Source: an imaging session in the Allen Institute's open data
# A moving eye acts twice on layer 2/3 of mouse visual cortex

For five minutes this mouse ran in front of a blank screen. Every so often its eye jumped sideways, and activity in the upper layers of its primary visual cortex more than doubled. The burst was about as strong as the activity at the onset of a high-contrast grating, and the cells that took part revealed which way the eye had gone.

The eye then had a second, longer-lasting effect. Wherever it came to rest, it carried the cells' receptive fields with it, so that the same photograph recruited a partly different set of neurons. The head was fixed, but gaze ranged over about 20 degrees. In this session a modest part of what looks like cortical unreliability, about a tenth of the variation in how alike two repeats were, could be traced to an image that had moved on the retina.

## The circuit and the experiment

Excitatory cells in layer 2/3 of primary visual cortex (V1) receive the retinal image by way of the thalamus and layer 4, and pass their output to higher visual areas. Each responds to a small region of visual space, its receptive field. Their dendrites also receive input from other cortical areas, from higher-order thalamus and from arousal systems. They are therefore well placed to combine what the animal sees with what it is doing.

The recording comes from the Allen Institute's V1 Deep Dive project. A 101-day-old female mouse expressing the calcium indicator GCaMP6s in excitatory neurons was imaged for an hour, in six planes 146 to 226 micrometres deep, six times per second. Many neurons appeared in several planes, and the 1,377 detected outlines amounted to about 852 distinct cells. "Activity" below means firing inferred from calcium signals.

The mouse had no task and was free to run. It saw drifting gratings, either filling the screen or confined to a 30-degree patch, as well as sparse bright and dark spots, sets of 12 and 118 photographs, a repeated two-minute film and the blank screen.

Full-screen gratings evoked tuned responses in 23% of cells, and the patch in 25%. The twelve photographs drove 25% selectively, the film drove 40% repeatably, and 16% had a receptive field that spots could map. Altogether 78% passed at least one of these tests, but only one cell passed all five.

## 1. Receptive fields travel with a wandering eye

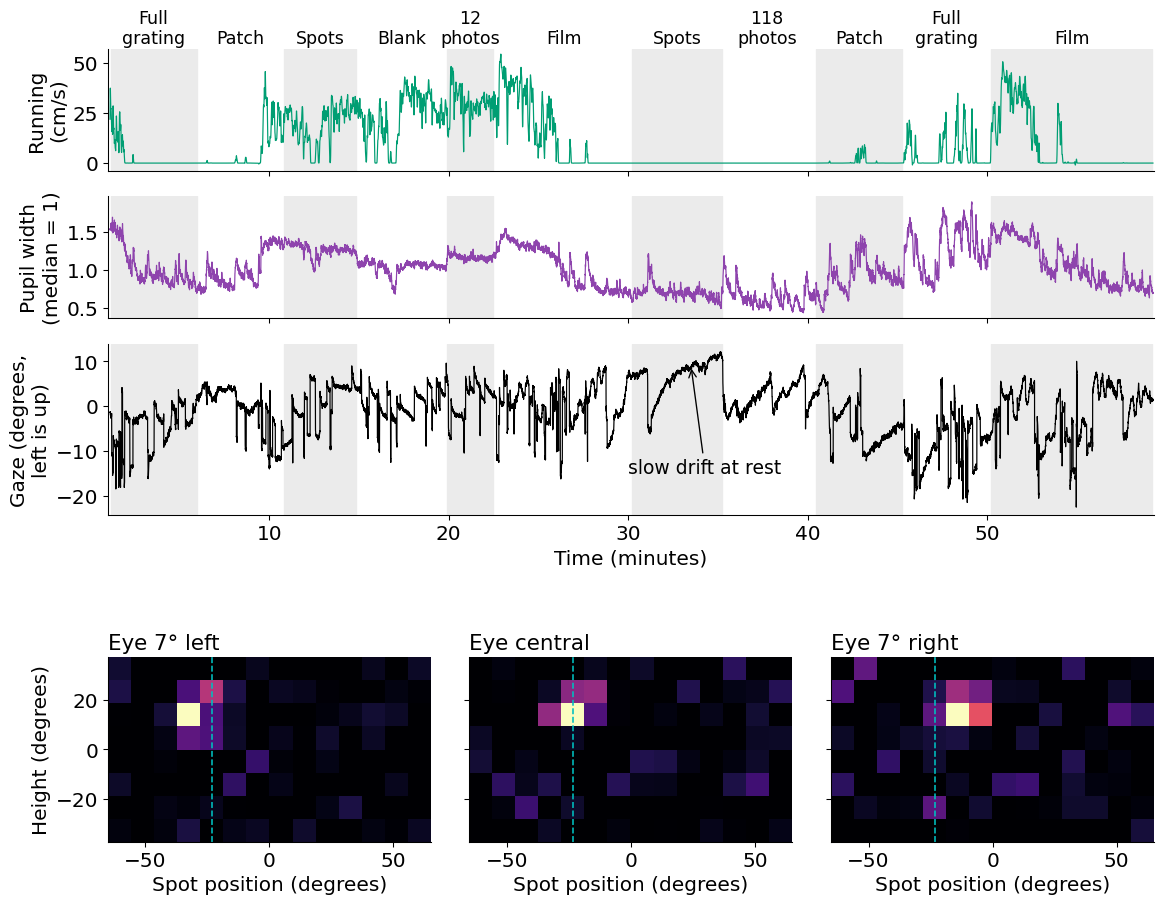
The upper traces show the hour's behaviour. The mouse ran 37% of the time, typically at 25 cm/s, but also sat still for 13 minutes at a stretch. Its pupil varied 2.5-fold in width. It made 216 saccades, the quick jumps of the eye, with a median size of about 9 degrees. They came 6.4 times a minute during running and 2.2 times a minute at rest.

Rest did not steady the gaze. In one quiet period the eye crept about 17 degrees to the left over four minutes without a detected saccade, while the pupil narrowed by almost half. During running the eye usually slid the other way, in 82% of five-second stretches outside the film, and saccades tended to carry it back. Relaxation of the eye muscles with drowsiness could explain the resting drift, but that is a guess.

The lower maps show where on the screen a spot excited the mappable cells. The centre of their joint receptive field moved by about one and a half spot widths between leftward and rightward gaze. With spots located on the screen, 97 cells had a detectable field. With spots located relative to the eye, 139 did. Allowing for gaze also improved the prediction of held-out responses, from a correlation of 0.19 to about 0.24, whereas gaze taken from the wrong moment made it worse. Fields followed the eye both during running and at rest, so the slow drift was a real rotation of the eye and not merely a tracking error caused by a shrinking pupil.

The mechanism is the expected one: V1 inherits a map of the retina. The surprise is the size of the effect in a head-fixed animal. The range of gaze was two-thirds the width of the grating patch aimed at these cells.

The cells' field shifts also provide the scale for eye movements in this account, assuming that spots were 9.3 degrees wide and that fields follow the eye one for one. All gaze angles are therefore approximate.

## 2. Saccades set off a burst even on a blank screen

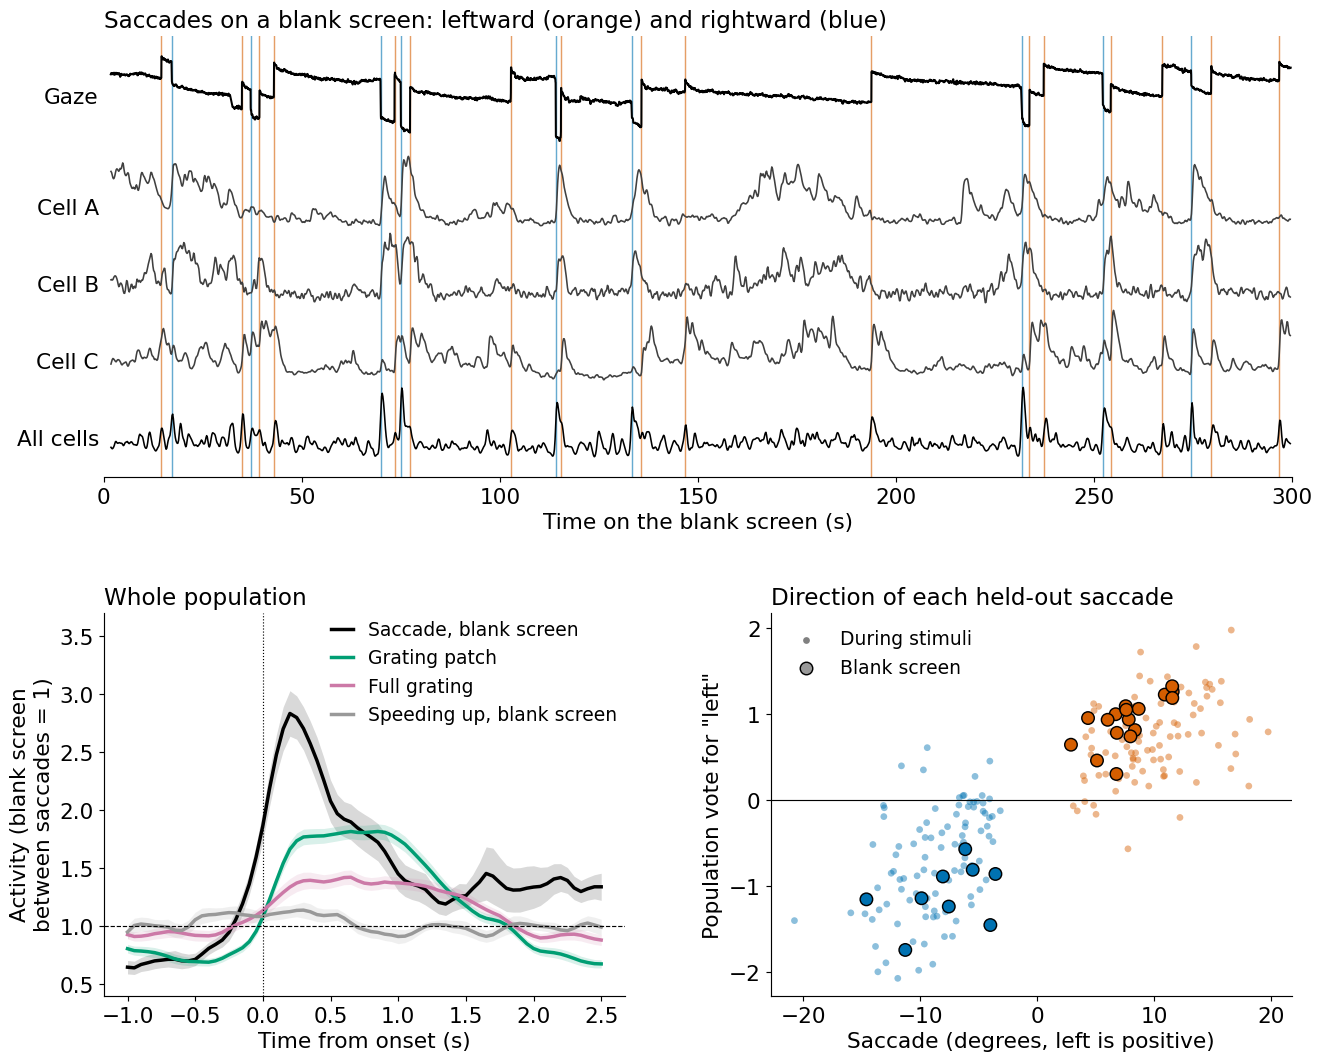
The top panel shows gaze, the fluorescence of three selected cells and the population's average activity during the blank period. In the half second after a saccade, population activity was 2.4 times its level in the quiet stretches between saccades. It exceeded that level after every one of the 26 saccades. Seventy-one cells (8%) were individually excited, where chance would give about nine, and only four were suppressed.

The burst reached 1.8 times the activity seen at the onset of an average full-screen grating (lower left). That comparison flatters the saccade, because most gratings arrived while the mouse was resting. Gratings shown during running came within about 15% of it. Saccades made during visual stimulation also roughly doubled activity.

The burst was brief. It peaked about 0.2 seconds after the eye moved and had fallen halfway back by 0.6 seconds. The middle half of the excited cells reached half of their peak fluorescence between 0.24 and 0.40 seconds. Cells answering a full-screen grating were more spread out, from 0.36 to 0.80 seconds. In both cases the order of cells repeated only weakly between separate sets of trials (correlations of 0.25 and 0.28). The dip and early rise before the saccade in the figure are largely by-products of inferring firing from calcium, and the imaging was too slow to tell whether firing began before the eye moved.

Saccades often came as the mouse sped up, but locomotion does not account for the burst. Abrupt accelerations without a saccade raised activity by only 12%, and decelerations lowered it by 8%. Saccades made with the wheel motionless still doubled it. The responses were also overwhelmingly increases that decayed like calcium signals, whereas movement of the brain should brighten some cells and dim others.

The excited cells kept about 90% of their response when the glow of surrounding tissue was subtracted in full. The average cell kept only about 40%, so part of the population's burst may belong to the axons and dendrites around the cell bodies.

Other work supplies a likely source. Miura and Scanziani (2022, Nature) found that mouse V1 responds to saccades even when both retinas are silenced. They traced the signal to the pulvinar, a thalamic nucleus that projects to the superficial layers. The cells here probably receive that input. This session cannot prove it, because the screen was lit and its edges moved across the retina with every saccade.

## 3. The burst tells which way the eye went

On the blank screen, 46 cells distinguished leftward from rightward saccades, against eight expected by chance. Thirty-four of them preferred rightward movements, as cells A and B do in the figure. The population as a whole was 1.6 times as active after rightward saccades as after leftward ones.

A weighted vote of the population gave the correct direction for all 26 blank-screen saccades, each held out in turn. With shuffled labels it typically scored 13 and never more than 20. Thirty randomly chosen cells were right 74% of the time, 100 cells 86% and 300 cells 96%. Activity about a second before the saccade scored only 17 of 26, no better than always answering "left".

The signal survived changes of scene. Over the whole session the population identified the direction of 200 of 216 saccades (lower right). A readout learned only from saccades made during gratings, spots, photographs and film classified all 26 blank-screen saccades correctly. One learned from saccades near wheel movement classified 30 of the 31 made with the wheel still.

A saccade sweeps the image across the retina, so ordinary motion-sensitive cells might seem enough to explain this. But a cell's preferred saccade direction was unrelated to its preferred direction of horizontal grating motion (correlation −0.01), although these gratings moved far more slowly than a saccade. Miura and Scanziani found the same independence with image shifts at saccadic speed. Nor were the saccade cells a separate, blind class: 70% also responded to a visual stimulus, close to the 78% for all cells.

Two direction signals thus seem to be laid independently over one population. This could let downstream areas tell self-made motion from motion in the world. The signal need not concern the eye alone, however. Head-fixed mice attempt to turn their heads when they make saccades (Zahler and colleagues, 2021, eLife), so the cells could be reporting a whole orienting movement.

## 4. A few degrees of gaze change which cells represent a picture

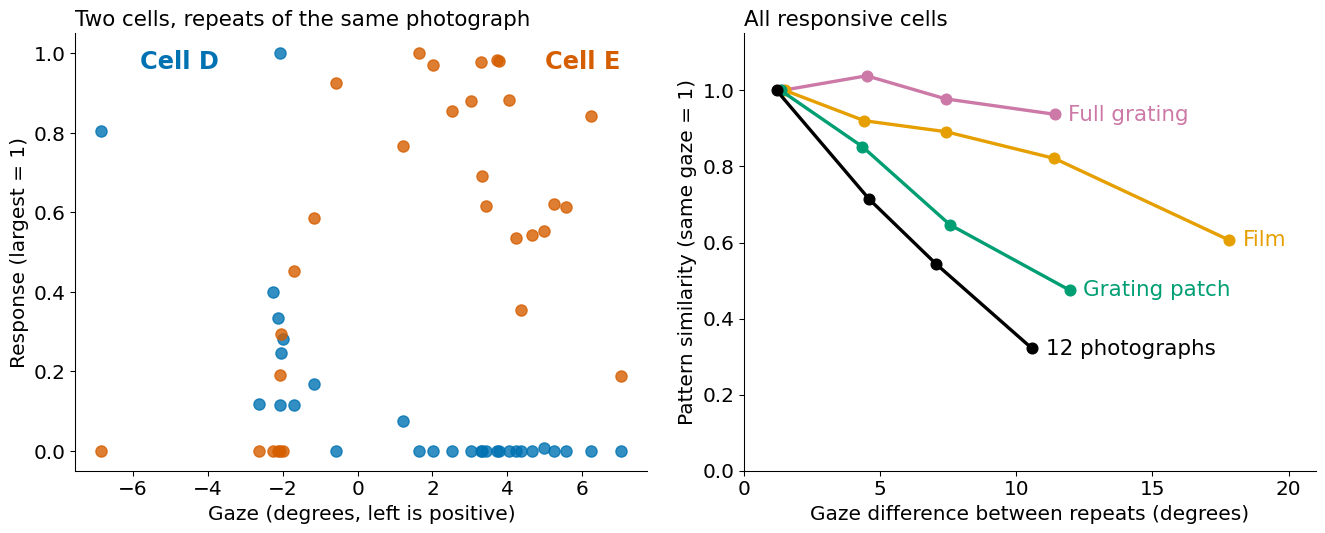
The twelve photographs provided a natural experiment. They cycled 40 times in a fixed order, about 0.3 seconds each, while the mouse ran almost without pause and its pupil stayed nearly constant. Its gaze, meanwhile, stepped between positions, lying mostly to the right in the first minute and to the left afterwards.

Some cells changed their response completely. In the left panel, two selected neurons trade places in answering the same photograph as the eye moves by about four degrees. Of 209 photograph-selective cells, 28 responded differently at two gaze positions 6.5 degrees apart, where about two would be expected by chance. Seventeen preferred one position and eleven the other. Total activity differed by only 2%, so gaze changed which cells fired and hardly altered how much the population fired.

The correlation between the population patterns on two single repeats, a noisy measure, was 0.17 when gaze matched within 3 degrees. It fell to 0.05 when gaze differed by more than 9 degrees. A readout trained at one gaze position named the photograph on 79% of new trials at that position and on 54% at the other. That is still far above the 8% expected by chance, so part of the code tolerated the shift.

Elapsed time explained little. Only three cells changed their response between two stretches about 50 seconds apart with nearly the same gaze. Repeats a minute or more apart with matching gaze were more alike (0.15) than repeats less than half a minute apart with gaze more than 6 degrees different (0.08).

Gratings test the mechanism (right panel). Shifting the eye over a full-screen drifting grating changes little except the timing of the stripes, and there the pattern barely changed, from 0.28 to 0.26. Shifting it over a patch moves the patch's border across receptive fields, and there similarity halved, from 0.29 to 0.14. A general modulation by eye position should have affected both. The simplest explanation is that the cells were seeing a different piece of the image.

## 5. Running strengthens the code, and half an hour does not erode it

During running, tuned cells responded nearly twice as strongly to their preferred full-screen grating and 1.7 times as strongly to their preferred patch. The boost remained when trials containing saccades were left out. Film responses grew less, by 25%, but became more repeatable. The same second of film gave patterns correlated at 0.25 when the mouse ran on both occasions, and at 0.17 when it rested on both.

The population identified which of the film's 120 seconds was playing on 81% of running trials and 66% of resting trials, though the size of that gap depended on the readout. Such readouts needed hundreds of cells. One hundred random cells identified the second of film 22% of the time, the photograph 36% of the time, and one of twelve grating directions 40% of the time. All 852 cells reached 72%, 92% and 72%.

Film repeats about 28 minutes apart were as alike as repeats about four minutes apart (0.19 and 0.18). For a given scene, gaze difference accounted for 9% of the variation in similarity, and overall pupil size, an index of arousal, for about 7%. Elapsed time added almost nothing, and neither did a mismatch in running once pupil and gaze were known. Most of the variation remained unexplained, some of it certainly measurement noise.

Stronger responses during running are well established and are usually attributed to neuromodulators acting partly through inhibitory interneurons, none of which were measured here. Sadeh and Clopath (2022, eLife) showed that changing arousal can masquerade as drift in the visual code, and noted that shifts of the eye may contribute. In this mouse, gaze mattered about as much as arousal, but neither produced a net drift over half an hour.

## 6. Enlarging a grating recruits different cells

The small patch lifted the average cell above its preceding level 2.4 times as much as the full-screen grating did, although it covered far less of the retina. Total activity during the two stimuli differed much less, by about 15%. Cells tuned to the patch kept a median of 31% of their response when the same grating filled the screen. This is surround suppression, which other work attributes partly to somatostatin interneurons that pool activity over a wide area of cortex.

Suppression was only half of the picture. Nearly as many cells were tuned to the full screen (193) as to the patch (209), and 90 were tuned to both. Noise explains part of that mismatch: separate halves of the trials shared about 60% of their tuned cells at the same size, and 35% at different sizes. But the full-screen cells kept a median of just 30% of their response when given the patch. The loss of response in both groups held at rest.

Stimulus size therefore changed the membership of the active group. Some full-screen cells may need drive from the surround. Others probably had receptive fields that the patch missed, particularly given the wandering eye, and this session cannot separate the two.

## 7. Eleven cells are most active when there is nothing to see

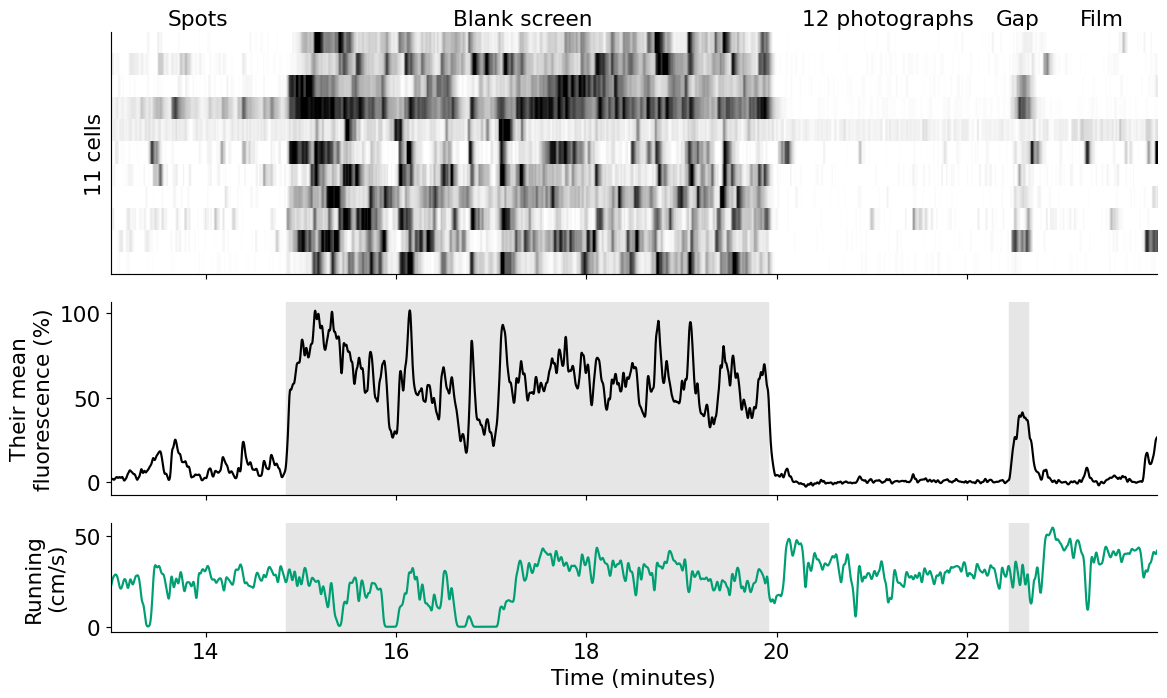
A handful of neurons switched on when the spots ended and stayed active through the five blank minutes. Eleven cells, 1.3% of the population and the extreme of a graded range, stood out in the first half of that period. In the second half they supplied 17% of all inferred activity. During the twelve photographs they supplied 1%. For comparison, the eleven cells most active during spots, photographs or film supplied 6 to 10% of the activity there.

Running alone did not drive them. With the mouse running throughout, their fluorescence stood 62% above baseline on the blank screen, 7% during the spots and 1% during the photographs. They thus lost most of their activity even when spots covered only 5% of the screen. Several of the cells came back on in a twelve-second gap before the film, and several in the one-second gaps between gratings. Brief pauses in running roughly halved their blank-screen signal.

They were scattered through all six planes and fluctuated largely independently (mean correlation 0.09). Seven of the eleven were excited by saccades, compared with 8% of all cells, although the population's saccade burst was just as strong without them.

They resemble the suppressed-by-contrast cells known from the retina, thalamus and cortex. One guess is that they receive strong movement-related input, which visually driven inhibition normally holds in check. Another is that they signal steady brightness: the pupil was 18% narrower on the blank screen than during the spots, so the light level may have differed. Either way, a sizeable share of the "spontaneous" activity in this piece of cortex came from a few cells that visual stimuli largely silenced.

## What this session adds

These are observations from one small volume of cortex in one mouse, and the blank screen was seen mostly while running. Within those limits, the same layer 2/3 population carried a brief, directional report of each eye movement and a sustained picture tied to the retina. That picture was stronger when the mouse was running and aroused, and gaze helped to decide which cells carried it. Whether higher areas use the first signal to compensate for the shifts in the second is a question this recording leaves open.

